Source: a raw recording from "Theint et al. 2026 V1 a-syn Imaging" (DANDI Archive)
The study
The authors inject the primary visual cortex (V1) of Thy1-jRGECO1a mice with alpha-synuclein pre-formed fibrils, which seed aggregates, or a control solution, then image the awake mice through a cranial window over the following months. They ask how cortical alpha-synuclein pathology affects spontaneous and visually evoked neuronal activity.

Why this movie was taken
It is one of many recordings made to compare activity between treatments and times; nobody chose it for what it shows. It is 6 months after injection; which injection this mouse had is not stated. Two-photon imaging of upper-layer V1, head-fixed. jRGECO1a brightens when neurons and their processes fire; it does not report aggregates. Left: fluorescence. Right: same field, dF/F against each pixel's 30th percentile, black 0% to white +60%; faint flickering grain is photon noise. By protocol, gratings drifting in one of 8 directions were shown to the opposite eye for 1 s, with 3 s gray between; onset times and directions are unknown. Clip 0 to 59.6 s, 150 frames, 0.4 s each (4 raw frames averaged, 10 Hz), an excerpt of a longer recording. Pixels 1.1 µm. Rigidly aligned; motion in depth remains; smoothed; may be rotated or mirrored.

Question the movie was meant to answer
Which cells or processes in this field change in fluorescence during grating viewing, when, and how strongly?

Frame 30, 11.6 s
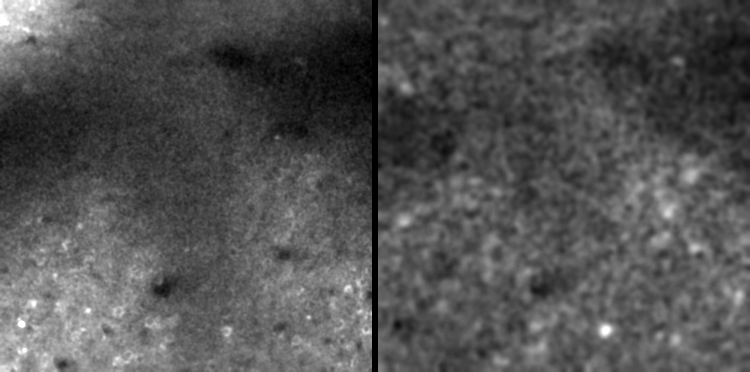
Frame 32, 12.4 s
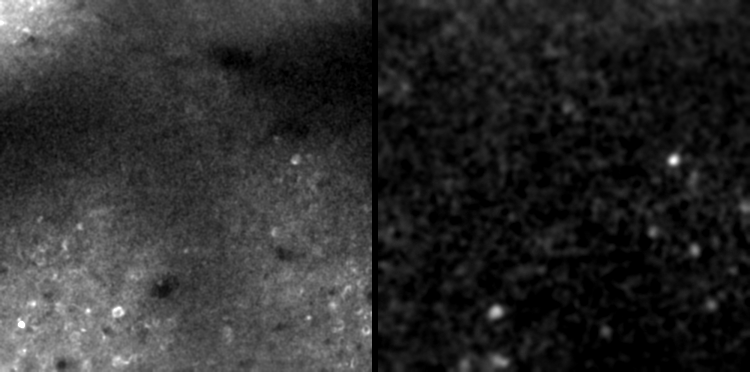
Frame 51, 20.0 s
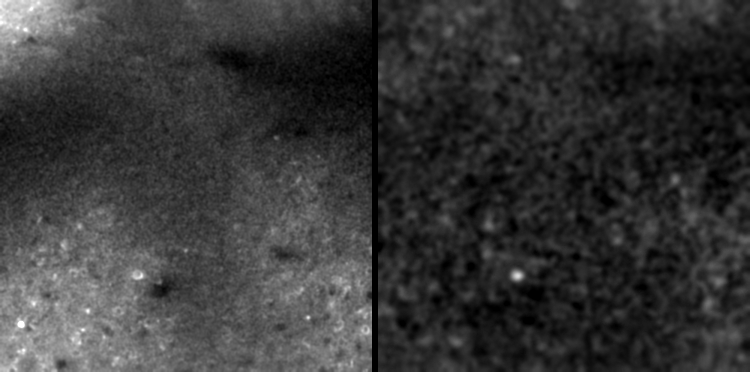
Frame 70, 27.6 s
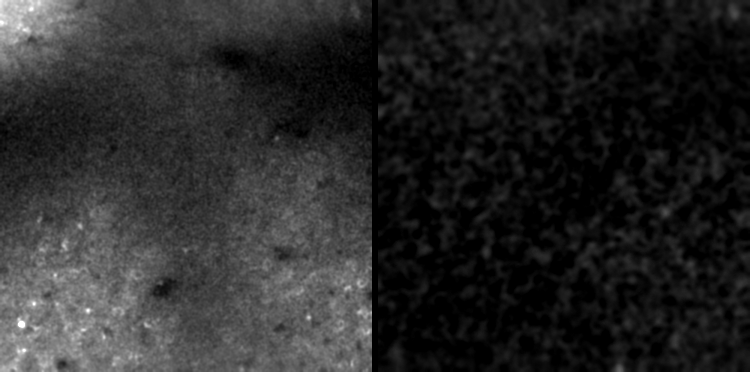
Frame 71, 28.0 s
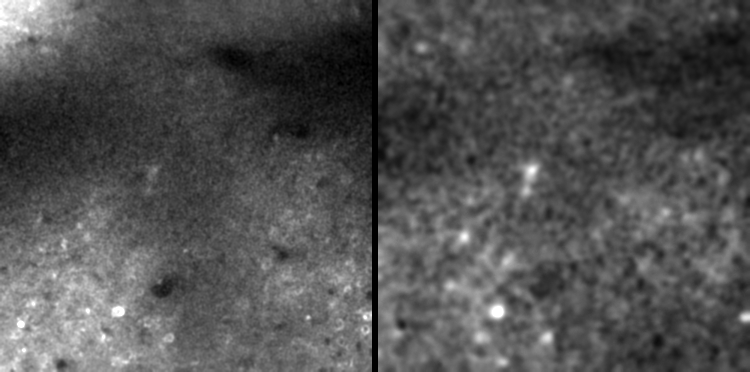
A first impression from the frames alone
One soma returns at 16 s steps, as an orientation-tuned cell should if opposite directions are four slots apart. Seen: a site at the same position is strong at 12.0-12.4 and 28.0 s, weaker at 44.0 s, and moderate at 8.4 and 56.0 s. The notes list only 12.0 and 28.0 s for this cell. The 12, 28 and 44 s events are 16 s apart. The 8.4 and 56.0 s events both fall one 4 s slot earlier in that cycle. Established: many V1 pyramidal cells respond to both directions of one orientation, with weaker responses to neighbouring angles. Inference: if the eight directions step in order, four slots later is the opposite direction and the previous slot is a neighbouring angle, so one orientation-tuned cell would give this set of times. It does not fire in every eligible slot (nothing evident near 24 or 40 s in the frames shown), so reliability is unknown.

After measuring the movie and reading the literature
A visual neuron repeats with the grating cycle
In one minute of film, a neuron in mouse visual cortex lit up at all 7 expected steps and only 1 of 8 others in a series of moving stripes, which fits an ordinary cell that prefers one stripe angle moving either way, although no stimulus log was available to prove it.

Three limits come first. There is no stimulus log, so no angle was tested. The excerpt covers under two 32 s cycles. In this movie, population similarity at 16 s is not significantly above that at 12 and 20 s (p=.23).

The cell is real and so are its times. A ring-shaped soma brightens at all five reported times, 44 s weakly. The first reader missed 24.8, 36.4 and 40.0 s; the ring is plain at 40.0 s. Nine of ten peaks fall within 0.8 s after a 4 s multiple; 41.2 s does not. Seven of seven slots in two adjacent classes of the 16 s cycle respond, against one of eight others. The class effect has p about .01 with neuropil correction but .15 without, and .034 with an automatic ROI, where the cell ranks only 14th of 46. Amplitude falls from .41 at 12 s to .13 at 44 s, and its 32 s repeat alone is not significant (p=.16).

The assumed stimulus order can be examined through the other cells. Population activity repeats at 32 s (r=.41). Slots 8 or 24 s apart, orthogonal in a 45-degree sequence, are least alike, and slots 16 s apart more alike (p=.003 without this cell). Among 5,040 possible orders, the sequence and its equivalents fit best here and in the same mouse at 3 months; in its second 6-month movie it ranks in the top 3.5%. Seventeen of 46 ROIs carry a 16 s class effect, against 2 of 52 in the spontaneous movie. Averaging or alignment did not create this, since the spontaneous movie was processed the same way and shows no such cycle.

Other mice do not confirm the order. Mouse 1019 repeats at 32 s but does not fit the sequence; mouse 15 shows no 32 s repeat. The claim is therefore confined to mouse 899.

The likeliest reading, about 80%, is ordinary orientation tuning with responses to both directions. Recurrence and grating-locking are seen; tuning is inferred; its cause and any synuclein effect are untested. PMC4846379, opened in passages, already shows orientation-tuned transients with this indicator and eight directions, and PMC7092962 reports larger null-direction responses in superficial cells. The source paper could not be opened. What remains is not new biology, only a partial recovery of stimulus order from one mouse's recordings.

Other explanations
1. Direction order different from a 45-degree sequence, with the cell tuned some other way: about 10%. For: 16 s not above 12/20 s here (p=.23); mouse 1019 repeats at 32 s (r=.27) but the sequence does not fit (r=-.09, lag-4 minus lags 3/5 = -.22). Against: the order search in mouse 899 and its 3-month movie (16 s above 12/20 s, p=.0013).

2. Chance recurrence in a cell picked for its pattern: about 7%. For: post hoc choice, automatic ROI p=.034, rank 14 of 46. Against: 4 s locking in 9 of 10 peaks; the three missed events are all grating-locked and two fall in eligible slots.

3. Arousal or movement in depth as sole cause: about 3%. For: neuropil +.16 and +.25 at 12.0 and 28.0 s, and the effect is not significant without neuropil correction (p=.15). Against: at 8.4, 40.0 and 56.0 s neuropil is only .04, .01, .01; other cells have other slots.

4. Two somata mixed: under 3%. For: footprint correlations down to .52. Against: centroids within 3.2 px horizontally and 0.9 vertically.

5. Alpha-synuclein effect: cannot be tested; injection unstated.

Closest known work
PMC4846379 (opened, passages), the nearest: jRGECO1a in mouse V1 L2/3, eight directions to the opposite eye, transients stable across trials and tuned to orientation. Same tuning, indicator and kind of stimulus. Differs: anesthetized in the Video 1 example, virus expression, 4 s gratings, known stimulus times.

PMC6181368 (opened, passages): Thy1-jRGECO1a mice, eight directions, tuned L2/3 cells; anesthetized.

PMC7092962 (opened, passages): superficial V1 neurons respond more to the null direction, consistent with a two-direction cell.

PMC3779894 (opened, passages): tuning indices in V1 projection axons; definitions only.

What is left as new: nothing biological; only the recovery of a likely slot structure from this file without its log.

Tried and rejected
- Neighbour bleed-through from (148,322): different times, and that cell is not grating-locked.
- Static-spot artefact: no matching series, though two spots reach about 2 SD at 12.0 s.
- Population result driven by this cell: unchanged without it.
- Per-cell lag-4 correlation: only 3 of 46 exceed .5, against 31 of 46 at 32 s. The class test is more lenient: 17 of 46.
- 16 s above 12/20 s: failed in this movie (p=.23) and in the second 6-month one (p=.25); held at 3 months (p=.0013).
- Sequential order in mice 1019 and 15: contrast p=.60 and .09; order r=-.09 and .32. Class effect in 3 of 47 and 3 of 52 cells, at chance.
- Mouse 15: no 32 s repeat (r=-.05).
- Same cell in other sessions: no match.
- Processing: averaging 4 raw frames (0.4 s) limits timing and could merge bursts, but 4 s is a whole 10 frames, so I checked that the averaging does not impose it: the spontaneous movie, made the same way, shows no 4 s or 32 s peak. Rigid alignment and a 30th-percentile baseline do not make 16 s structure. The single optical plane leaves depth motion in. The 59.6 s excerpt gives only two passes per direction (one for the eighth), the main weakness.

